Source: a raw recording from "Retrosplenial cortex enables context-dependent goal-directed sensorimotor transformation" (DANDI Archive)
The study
Thirsty head-fixed mice lick for water within 1 s of a brief deflection of one whisker, rewarded only under one of two alternating background noises; licking after a tone is always rewarded. The authors ask how context changes the flow of cortical activity from sensation to movement.

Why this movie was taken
It is one of many sessions combining imaging with a blue laser spot aimed at one site per trial. Awake mouse PB189, probably VGAT-ChR2 (inferred), where the laser excites inhibitory neurons. Left dorsal cortex through the skull; anterior right, lateral up, midline along the bottom. jRGECO1a dF/F: brighter means more population calcium, but blood volume also alters brightness and a bright spot under the laser is a light artefact. No single cells; 27.8 µm pixels; 0.1 s per frame (5 averaged). Four 5 s trials are joined, with jumps at 5, 10 and 15 s. Brown noise, whisker not rewarded. Laser and trial: 1-2 s, no stimulus, x 16%, y 89% (from left, top); 6-7 s, whisker at 6.0, lick ~6.6, no water, x 16%, y 17%; 11-12 s, no stimulus, control site off the left edge; 16-17 s, tone at 16.0, lick ~16.4, water, control site. Whisker S1 is near (36,42), retrosplenial (43,90).

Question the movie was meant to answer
Where and when does cortical fluorescence change, if at all, around each stimulus, laser period and lick?

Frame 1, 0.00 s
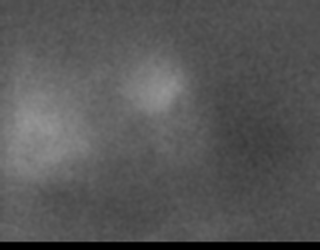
The jRGECO1a signal pools calcium from many neurons in left dorsal cortex of an awake, thirsty mouse. Normally a whisker deflection reaches whisker S1 through the thalamus, and activity then spreads to secondary somatosensory and motor areas; in trained mice, frontal and tongue-jaw motor areas help turn it into a lick. Excitatory cells drive that spread and local inhibitory cells limit it. If this mouse is VGAT-ChR2, blue light will excite inhibitory neurons and silence nearby excitatory output, testing whether a site matters for licking. In this brown-noise context a whisker lick earns nothing, while a tone lick still earns water.

Before any laser or stimulus, the cortex is already active, and unevenly so. Calcium is raised in a broad posterior territory, probably visual cortex, and in a compact patch about 1.4 mm anterior and slightly lateral to the whisker S1 landmark. Forelimb cortex lies well medial to that (PMC10097678), so the patch is probably face somatosensory cortex, serving the snout or mouth. Frontal cortex is lower, and retrosplenial cortex along the midline shows no strong focus. In other awake mice such patterns accompany spontaneous activity, whisking or limb movement, but behaviour is not visible here, and blood volume could contribute. Later responses must therefore be judged against this shifting background, not a silent cortex.

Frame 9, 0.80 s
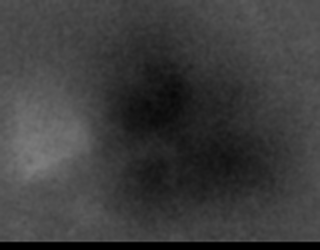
The sensorimotor cortex runs through a flickering burst and then a deep drop in population activity on its own, with no stimulus and before the laser begins. The face somatosensory patch strengthens at 0.1 s, drops for one frame at 0.2 s together with medial parietal and frontal cortex, returns at 0.3 s and is gone by 0.5 s. By 0.7 s that patch and a separate frontal motor spot are both low, and by 0.8 s low calcium spans much of the cortex between them. Posterior, probably visual, cortex fades by 0.6 s but is raised again at 0.7 to 0.8 s, so the drop is regional rather than global.

Excitatory neurons there probably stopped firing together, through loss of shared thalamic or corticocortical drive. The paired sensory and motor lows fit their known reciprocal connections. Blood volume after the burst could deepen the dip, but usually changes more slowly. Low calcium in sensorimotor cortex just after 1 s therefore cannot by itself be credited to laser-driven inhibition.

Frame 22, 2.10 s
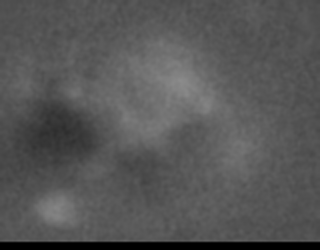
The cortex spends the whole laser second in a deep, wide low, then rebounds as the light ends. Before that, posterior, probably visual, cortex has lost its raised calcium at 0.9 to 1.0 s, too early to credit to the laser, while small foci near whisker S1 and anteromedial to it light up briefly. In the first full laser frame, 1.1 s, calcium falls across most of the field and is deepest in posterior cortex lateral to the laser site and in medial cortex anterior to it. Sensorimotor cortex is deepest at 1.2 s and recovers in its frontal part by 1.6 s, while the posterior low persists to 2.0 s. At 2.1 s somatosensory calcium is broadly raised and the posterior low is much shallower, as the light spot falls to about half its strength.

Light-driven inhibitory neurons could be silencing posterior cortex and withdrawing excitation from connected areas, with release at laser offset. In VGAT-ChR2 mice, silencing can extend more than 1 mm beyond the directly excited inhibitory cells, and offset brings rebound excitation (PMC6892606), which fits the place, duration and ending seen here. However, both the sensorimotor and posterior falls began before the light, so a spontaneous low that inhibition deepened or prolonged is also plausible in one trial. The spot itself is light artefact, hiding activity beneath it.

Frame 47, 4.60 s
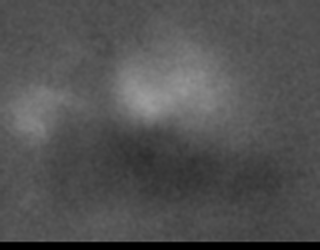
With the laser off, the cortex rebounds and then keeps cycling between activity and quiet without any stimulus. The rebound is broadest at 2.2 to 2.4 s, when somatosensory cortex, the frontal motor spot and posterior cortex, including the former laser site, are all raised; it has almost gone by 2.9 s. Somatosensory calcium then returns by 3.4 s as two foci anterior to the whisker S1 landmark, fades somewhat by 3.9 s, and is strong again at 4.1 to 4.2 s alongside posterior, probably visual, cortex.

At 4.5 s sensorimotor cortex dips and frontal cortex is low; by 4.6 s face somatosensory cortex is active again while a low stretches through medial cortex from parietal to frontal areas. Sensory and motor areas therefore do not always move together, which weakens my earlier reading of their paired lows as reciprocal coupling. Shifting thalamic drive and arousal, or unseen movement, probably redistribute excitation; blood volume could deepen the medial low.

The first rebound starts as the light ends, as release from inhibition would, and is wider than the later surges. Those surges, though, show that somatosensory cortex can rise as strongly without a preceding laser.

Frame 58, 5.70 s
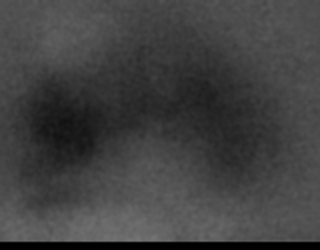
The cortex keeps switching spontaneously between activity and quiet, in two different trials. As the first trial ends, lateral somatosensory activity collapses at 4.8 s and posterior and medial cortex are deeply low, leaving a small sensorimotor island weakly active. This low lasts a single 0.1 s frame: by 4.9 s calcium is raised again in posterior, medial and somatosensory cortex, so the cortex can enter and leave a wide low abruptly without light or stimulus. The mixed pattern at 5.0 s belongs to a new trial.

In this trial, posterior, probably visual, cortex falls at 5.2 s, partly recovers, and is low again by 5.5 s, while sensorimotor cortex raises calcium in a band from somatosensory toward frontal motor areas. By 5.7 s that band has gone, and low calcium arcs from posterior cortex through whisker S1 to frontal cortex. Synchronous loss of excitatory firing probably explains so fast a drop; blood volume usually changes more slowly. Retrosplenial cortex stays mildly raised, so the low is not global.

No laser or whisker deflection has yet occurred in this trial, so a rise after 6.0 s could partly be spontaneous rebound.

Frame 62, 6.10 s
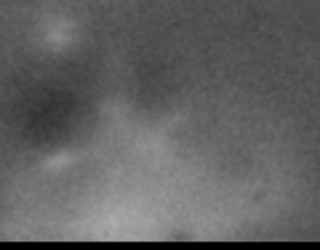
The whisker deflection and laser arrive as the cortex leaves its spontaneous low, and calcium then rises widely within about 0.1 s. Somatosensory cortex anterior to whisker S1 flickers up at 5.8 s and is nearly back down by 5.9 s, so the low was not stable.

At 6.0 s whisker S1 is slightly raised between two lows; by 6.1 s it is clearer, continuous with a stronger rise through medial parietal and retrosplenial cortex. Thalamic input exciting S1 neurons would fit this timing, but S1 is not the strongest site. Retrosplenial calcium was already mildly raised, so rebound or arousal probably contributes, and stray laser light could add to a step this broad. The lick is still about 0.5 s away.

The posterolateral spot is mainly laser artefact over a patch that was already mildly raised. A separate small posteromedial focus could be activity or light. Posterior, probably visual, cortex stays low but becomes shallower, so no new inhibition is evident.

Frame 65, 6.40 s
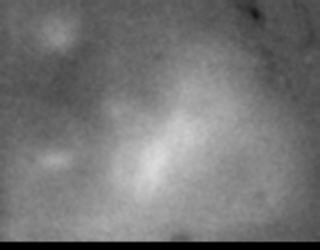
The cortex now recruits a broad sensorimotor band in the last 0.2 s before the recorded lick. The medial retrosplenial rise eases slightly at 6.2 s and then builds again with the rest of the cortex. By 6.2 to 6.3 s a focus forms anteromedial to whisker S1, at the expected place of hindlimb somatosensory cortex (PMC10097678). By 6.4 s it is much stronger and extends anterolaterally through probable forelimb toward mouth cortex, with a weaker rise in frontal motor areas.

Whisker S1 stays only modestly raised, at less than half the limb signal, so simple spread of a whisker response is unlikely to account for the whole band. Excitatory neurons there are probably driven by motor preparation, or by feedback from body and face movements beginning before tongue contact. Vessel-like dark marks sharpening at the anterolateral edge may reflect brain motion, which would fit. Spontaneous rebound could still contribute.

The posterior low keeps filling in, giving no sign of spreading inhibition. The posteromedial focus stays steady at about 1.5 to 2 mm from the whisker S1 landmark and well away from the light. A higher visual area responding to the flash could explain it: such a focus also appears at laser onset in other jRGECO1a recordings but not in a tdTomato one, which argues against blood or movement, though not against stray light on the indicator.

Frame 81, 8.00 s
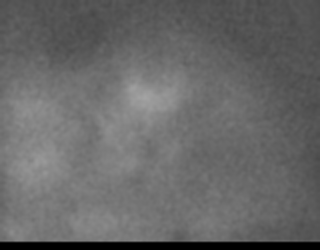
Around the lick, the cortex recruits sensorimotor areas in sequence, then quiets over about a second. By 6.5 s, just before the recorded lick, a compact focus appears anterior to whisker S1, probably in mouth somatosensory cortex, and it is strongest at 6.6 to 6.7 s. By 6.9 s it has merged into the background, and the strongest calcium is medial, in probable forelimb and hindlimb cortex, where the display saturates until 7.1 s. Body movement and its sensory feedback probably drive these neurons, rather than tongue contact alone. The surge begins while the laser is on, so it is not rebound from laser offset; water cannot explain it either.

The surge is still strong at 7.2 s, has lost about half its height by 7.5 s and three quarters by 8.0 s, when a weak somatosensory patch and a mild rise in posterior, probably visual, cortex stand out.

Cortex beside the laser site is low at 6.7 to 6.9 s, brightens as the laser ends, and is low again at 8.0 s without light. This is weak evidence for local inhibition and release. The posteromedial focus fades under the laser and strengthens after it, which favours neural activity over steady stray light.

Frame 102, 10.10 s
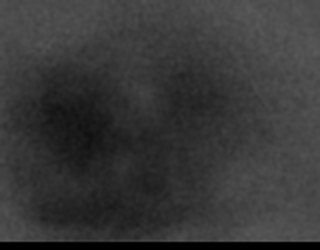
With the laser off and the lick about 1.5 s past, the cortex settles into slower, weaker fluctuations, with posterior and orofacial areas now prominent rather than the limb region of the lick surge. Posterior, probably visual, cortex dims by 8.4 s, recovers by 8.7 s, dips briefly at 9.2 to 9.3 s and is high again from 9.5 to 9.8 s. Tongue-jaw sensorimotor cortex rises from 8.7 s, is clearest at 9.4 to 9.5 s, then fades within 0.4 s, while anterior frontal motor cortex hardly changes; the face somatosensory patch weakens by 9.0 s. Posteromedial and retrosplenial cortex dips briefly at 8.9 s and again at 9.4 s.

Small mouth movements after the unrewarded lick, arousal or unseen whisking could drive these rises; none is visible. A thin branched line in medial parietal cortex from 8.5 s looks like a vessel, so blood volume or brain motion contributes too.

The deep low at 10.1 s belongs to a third trial, not a collapse from 9.8 s. It spans posterior, posteromedial and frontal cortex, sparing somatosensory cortex slightly, and precedes the control laser by 0.9 s. Any rise during that laser could therefore be spontaneous recovery.

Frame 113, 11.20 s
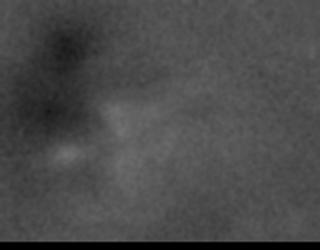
The cortex rebounds from its opening low region by region, before the control laser begins, and then changes again as the light comes on. Medial parietal cortex lights up first, at 10.2 to 10.3 s, while low calcium splits into posterior and lateral sensorimotor basins. The posterior basin, probably visual cortex, is deepest at 10.6 s. By 10.8 s a strong focus just anterolateral to whisker S1, probably somatosensory, has replaced the lateral basin, alongside a small frontal motor spot. Their joint activation revives the idea of intermittent sensorimotor coupling, though unseen movement could drive both.

Both foci are gone by 11.0 s, and activity shifts to medial parietal cortex and then also the whisker S1 region, with no whisker deflection. At 11.1 to 11.2 s, in the first full laser frames, a new low forms laterally, in probable auditory and lateral visual cortex, beside the posterior low that was already there.

The light is aimed just outside the field, but the lateral low is probably linked to it. The same lateral cortex dips by about 2% in all five off-field laser periods of two other jRGECO1a recordings and does not in a tdTomato mouse. Inhibition spreading from the edge, or a visual response to the flash, could explain it. A small posteromedial focus resembling the earlier one is also clear at 11.2 s.

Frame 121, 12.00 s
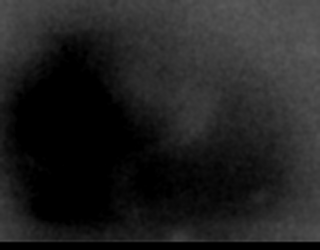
The cortex raises activity in face and orofacial areas while posterior and lateral cortex stay low under the control light, then falls into one of the deepest, widest lows so far. Calcium strengthens anterior to whisker S1 at 11.4 to 11.5 s, with a weaker band reaching toward frontal motor cortex. By 11.7 s that focus has faded and one in tongue-jaw cortex, just anterior to it, is strongest. Because the orofacial and frontal band was already raised, this looks more like loss of the somatosensory part than a wave passing forward; an unseen mouth movement could drive both.

The lateral low holds nearly constant through the laser second, which fits a sustained effect of the light better than drifting spontaneous activity. The posterior low, probably visual cortex, persists too, spreads medially at 11.7 s and partly recovers by 11.9 s. At 12.0 s the low engulfs whisker S1, posteromedial and medial frontal cortex, sparing the lateral orofacial margin. A similar one-frame, field-wide drop came at 4.8 s with no laser, so synchronous loss of firing remains likely. In the first trial the light was still at full strength in the matching frame, so loss of stray light does not explain it.

The posteromedial focus has mostly disappeared by 11.3 s with the laser on, favouring activity over steady stray light.

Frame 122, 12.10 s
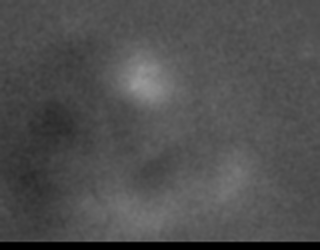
The cortex reverses its wide low within 0.1 s as the control laser ends, and three activity foci emerge. Calcium is strongest in the recurring patch just anterolateral to whisker S1, probably somatosensory cortex, with a weaker frontal spot, probably motor, and a mild rise along medial parietal and retrosplenial cortex. The somatosensory and frontal foci also appeared together at 10.8 s, so shared corticocortical or thalamic drive is plausible, though unseen whisking or limb movement could activate both. Posterior, probably visual, cortex stays relatively low but much shallower, and a small low persists in parietal cortex anteromedial to whisker S1.

The lateral low that began with the light also ends here, stepping up by about 3%. Two processes may therefore overlap: a brief field-wide low like the one at 4.8 s, which came and went without any laser, and release of lateral and posterior cortex from an effect of the off-field light. The step cannot separate them, and it should not be read simply as rebound or as an optical effect of laser offset.

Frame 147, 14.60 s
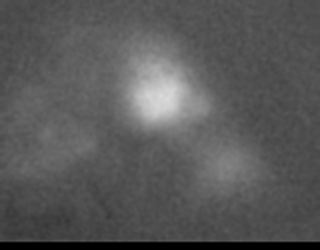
The cortex keeps exchanging activity between posterior and orofacial networks, with no stimulus and the laser off. By 12.5 s posterior, probably visual, cortex has rebounded together with a band through tongue-jaw cortex, while the face somatosensory patch has become a low. Posterior calcium stays high past 13.0 s as the low shifts anteromedially by 12.9 s, and the tongue-jaw band strengthens to 13.3 s. The posterior recovery starts as the control light ends. Posterior and lateral cortex also rises at most off-field laser offsets in other jRGECO1a recordings, so release from an effect of that light is possible, as at the first laser's end.

By 13.6 s calcium is raised beside whisker S1, and by 13.8 s a focus in tongue-jaw cortex is strong while whisker S1 shows a small focus without any deflection. Self-generated whisking or facial movement could drive both. Calcium then falls across sensorimotor and frontal cortex by 14.2 s.

Face somatosensory cortex bursts at 14.3 s, drops at once, and surges most strongly at 14.6 s together with the frontal motor spot. This pairing, also seen at 10.8 and 12.1 s, strengthens the case for intermittent sensorimotor coupling, though movement could recruit both.

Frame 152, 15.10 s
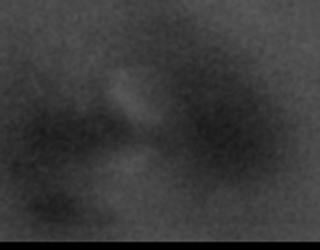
Somatosensory cortex ends its surge abruptly as the third trial closes, and a separate surge is already present when the fourth trial opens at 15.0 s. The 14.6 s patch is mostly gone by 14.7 s, with low calcium from lateral to medial frontal cortex. Probable limb cortex is then weakly active as a band that narrows and shifts medially by 14.9 s.

In the new trial, calcium is strong just anterior to whisker S1, with weaker medial parietal and frontal motor spots. By 15.1 s only faint remnants survive between deep posterior and frontal lows, well before the tone. Spontaneous state changes or unseen movement could drive this.

Posteromedial cortex at the first trial's laser site is low at 14.9 s and again at 15.1 s without light there. Such brief, local lows are ordinary here, but they do not match the wide low that filled the first laser second, so they neither prove nor exclude inhibition there. Losses this fast are quicker than jRGECO1a's half-decay of about 0.4 s after strong firing in fly neurons (PMC4846379). Frame-to-frame changes in a tdTomato mouse are several times smaller at most sites, so blood or motion is unlikely to be the main cause, and how the calcium falls so quickly stays open.

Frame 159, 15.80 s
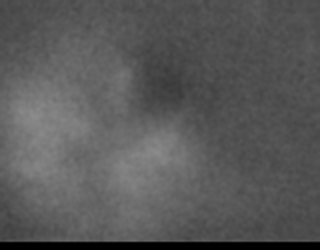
The cortex moves from sensorimotor to posterior activity and then toward limb cortex, with no tone or laser yet. At 15.2 s the recurring face somatosensory patch is raised, with a faint frontal motor spot, while posterior, probably visual, cortex reaches this trial's deepest low. By 15.3 s posterior calcium is high, joined by a focus at whisker S1 without any deflection, yet the somatosensory patch is still as active as before. The two networks are therefore briefly up together rather than trading places. Synchronous firing could produce so fast a posterior rise, which blood volume could not easily match; self-generated whisking or arousal may drive both areas.

Sensorimotor cortex falls broadly only at 15.4 s. By 15.6 s the deepest lows lie at nearly the same somatosensory and frontal sites that were active at 15.2 s, so the pair also quiets together, supporting intermittent coupling and reviving my earlier reading of paired lows.

Posterior calcium is fading by 15.8 s as probable limb cortex, anteromedial to whisker S1, becomes active. That medial activity precedes the tone by 0.2 s, so its continuation cannot be credited to sound.

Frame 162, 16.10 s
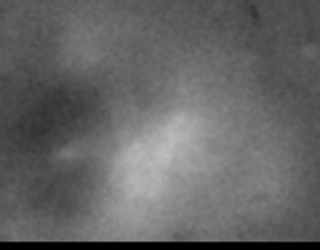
The cortex recruits a wide medial sensorimotor territory in the first full frame after the tone, about 0.3 s before the lick. Probable limb cortex was already active, strengthening at 15.9 s and weakening by 16.0 s, so the much stronger, broader rise at 16.1 s, reaching frontal motor cortex, is a new surge. Tone-driven licking and body movement could excite these neurons, as in the pre-lick band at 6.4 s. A vessel-like mark sharpening anterolaterally fits brain motion.

A lateral patch behind whisker S1, probably auditory cortex, was mildly raised before the tone and strengthens at 16.1 s, consistent with thalamic sound input. The off-field light was followed by a fall in this cortex in the no-tone third trial, so the light does not explain the rise. Posterior, probably visual, cortex began falling before the tone, and the low deepens at 16.1 s.

The small posteromedial focus reappears within it, for the third time at a laser onset. Other jRGECO1a recordings show it at laser onset too, while a tdTomato one does not, so it probably is activity triggered by seeing the flash, although stray light on the indicator is not excluded.

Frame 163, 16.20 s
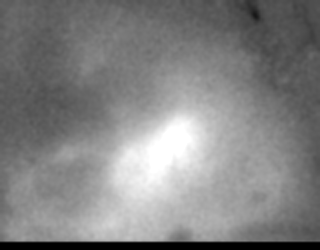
The cortex amplifies its surge after the tone about 0.2 s before the recorded lick. Probable limb cortex brightens until the display saturates, most strongly in its forelimb part, while weaker activity widens into frontal motor, medial parietal and retrosplenial cortex. The same limb territory peaked around the second trial's lick, so two different cues lead to a similar pattern. Here it precedes both the lick and the water, so tongue contact and reward cannot explain it. Excitatory neurons are probably driven by movement commands together with feedback from a body movement that begins before the tongue reaches the spout. Darker vessel marks anterolaterally support brain motion, which could distort the signal there.

Whisker S1 rises only modestly, and the probable auditory patch stands out less as nearby cortex brightens, so sound input alone does not account for the surge. Posterior, probably visual, cortex stays relatively low but becomes shallower. The posteromedial focus now blends into an arc of raised calcium around the first laser site, so part of it is probably activity.

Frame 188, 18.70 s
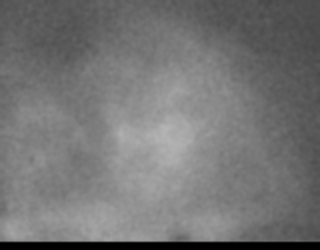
The cortex keeps its sensorimotor network active for about two seconds after the rewarded lick, then relaxes. Probable limb cortex has weakened by 16.6 s, but at 17.0 to 17.2 s it surges again more posteromedially, in probable hindlimb cortex, paired with a focus anterior to whisker S1, probably in mouth cortex. Both persist at 17.4 s alongside raised retrosplenial cortex. Repeated licking and swallowing of the water, with sensory feedback, probably drive them. The sharp marks at the anterolateral edge last to 17.4 s and vanish by 17.9 s, fitting brain motion that may distort signals there.

The mouth focus is gone by 17.9 s, while limb cortex declines, rises once more at 18.4 to 18.5 s and has dropped below half its peak by 18.7 s. After the unrewarded lick the limb signal had halved by 7.5 s, within a second, so water probably prolongs it, though single trials and slow blood-volume changes limit that comparison.

The probable auditory patch is lost by 16.6 s, consistent with a brief sound response. It and posterior, probably visual, cortex then sit near baseline, standing out as low beside the surge, until both step up by about 2% at 17.1 to 17.2 s, when the control light ends. Release from an effect of that light is possible, since posterior and lateral cortex also rises at most such offsets in other jRGECO1a recordings.

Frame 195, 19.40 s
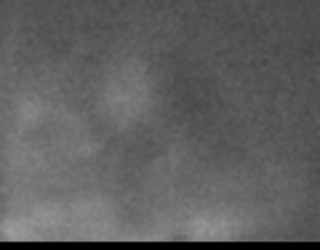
The limb cortex finishes its post-lick decline, and activity narrows to whisker S1, posterior cortex and the midline. The limb patch fades by 19.0 s and its territory is one of the lower parts of the field by 19.2 to 19.4 s, so the movement and feedback that probably sustained it seem to have ended.

The nearby somatosensory areas do not fall together. At 18.9 s a small low beside whisker S1 is flanked by an anterior focus in probable mouth cortex. By 19.4 s this is reversed: whisker S1 is raised without any deflection, and the mouth region has fallen to about baseline. Self-generated whisking could excite S1, and local inhibition might sharpen the contrast, but neither is visible.

Posterior, probably visual, cortex brightens by 19.2 s, then weakens. Retrosplenial and medial frontal cortex stay mildly raised, so frontal activity here is separate from the somatosensory low, limiting my coupling idea. The wider dimming could include falling blood volume.

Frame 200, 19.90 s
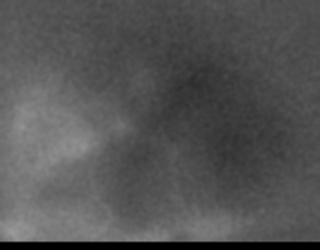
The cortex ends the trial split between an active posterior network and a quiet sensorimotor one, with no stimulus or laser. Posterior, probably visual, cortex gains calcium slowly from 19.5 s, while the low in mouth cortex deepens and spreads into frontal motor areas by 19.9 s. The raised medial frontal margin shrinks but persists, as does retrosplenial activity. Shifting arousal or thalamic drive, or the end of licking, probably withdraws excitation from sensorimotor cortex; falling blood volume could deepen this slower decline.

The focus at the anterolateral side of whisker S1 narrows by 19.6 s, vanishes at 19.7 s, returns at 19.8 s and is nearly gone at 19.9 s. Self-generated whisking could drive brief bursts, but losses this fast outpace jRGECO1a's usual decay, so what ends them is unclear.

Posteromedial cortex near the first laser site also dips at 19.6 to 19.7 s and recovers at 19.8 s without light. This shows that local dips there are spontaneous at times, but it is far shorter and shallower than the low beside that site during the first laser, so it says little about inhibition then.

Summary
The left dorsal cortex moves between network states, with shared excitatory drive probably raising calcium in groups of areas and inhibition limiting it. Without any stimulus, a face somatosensory patch and a frontal motor spot tend to rise and fall together, as at 10.8, 12.1 and 14.6 s. Posterior (probably visual) cortex varies largely independently of them: both are active at 0.0 s, sensorimotor cortex quiets alone by 0.8 s, and at 15.3 s posterior cortex rises while the face patch stays active until 15.4 s.

Around both licks, probable limb cortex leads a broad surge. After the whisker deflection, a medial parietal and retrosplenial rise at 6.1 s gives way to a sensorimotor band at 6.4 s, with a mouth focus by 6.5 s; limb calcium saturates the display at about 7 s and halves by 7.5 s. After the tone, the surge starts at 16.1 s and saturates at 16.2 s, peaks again at 17.0 to 17.2 s and has halved only by 18.7 s. Movement commands and body feedback probably drive both. By 19.9 s posterior cortex is active and sensorimotor cortex quiet.

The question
The movie answers partly. The clearest event-linked change is the limb surge before each lick (6.3 to 6.4 s, 16.1 to 16.2 s). Whisker S1 rises only modestly at 6.1 s, mixed with a wider rise out of a spontaneous low; probable auditory cortex, mildly raised beforehand, strengthens at 16.1 to 16.2 s.

Laser-driven silencing is suggested but not proven. The wide low at 1.1 to 2.0 s began before the light, but it fills the laser second, is deepest beside the laser site at first and in posterior cortex at the end, and reverses as the light stops; no second without laser is as low. Silencing that spreads over a millimetre and rebounds is known from VGAT-ChR2 mice (PMC6892606). The control light is not neutral either: posterolateral cortex is low from 11.1 to 12.0 s and recovers at 12.1 s, and steps up at 17.1 to 17.2 s. The one-frame, field-wide low at 12.0 s resembles a laser-free one at 4.8 s. Single trials without an unlasered whisker trial, and with no rewarded context, cannot isolate laser or context effects.

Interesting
1. Limb cortex surges before licks to two different cues. It may report postural or limb movement accompanying the lick. Fairly sure of the pattern, because whisker and tone trials with licks in other recordings show it and two whisker trials without a lick show much less; less sure of the cause. Test: film the body, align many trials to movement onset, and correct for haemodynamics and motion.

2. Light aimed outside the field still changes posterior cortex: posterolateral calcium dips during it and a small posteromedial focus appears at its onset (also at 6.1 s with the light elsewhere). Other jRGECO1a recordings repeat the dip in all five such periods and the focus in several; a tdTomato mouse shows neither, so blood and movement are unlikely. The mouse may see the flash, or inhibition may spread from the edge. Moderate confidence in the effect, low in the cause. Test: mask the eyes, and use opsin-negative jRGECO1a mice.

3. A face somatosensory patch and a frontal spot, near tongue-jaw and anterolateral motor cortex, are coupled without stimulus (correlation about 0.6), while posterior and sensorimotor calcium are nearly uncorrelated (about 0.1 to 0.2). Facial movement or corticocortical drive could link the pair. Moderately sure of the pattern. Test: correlate long recordings with whisking and jaw video, then silence either site.

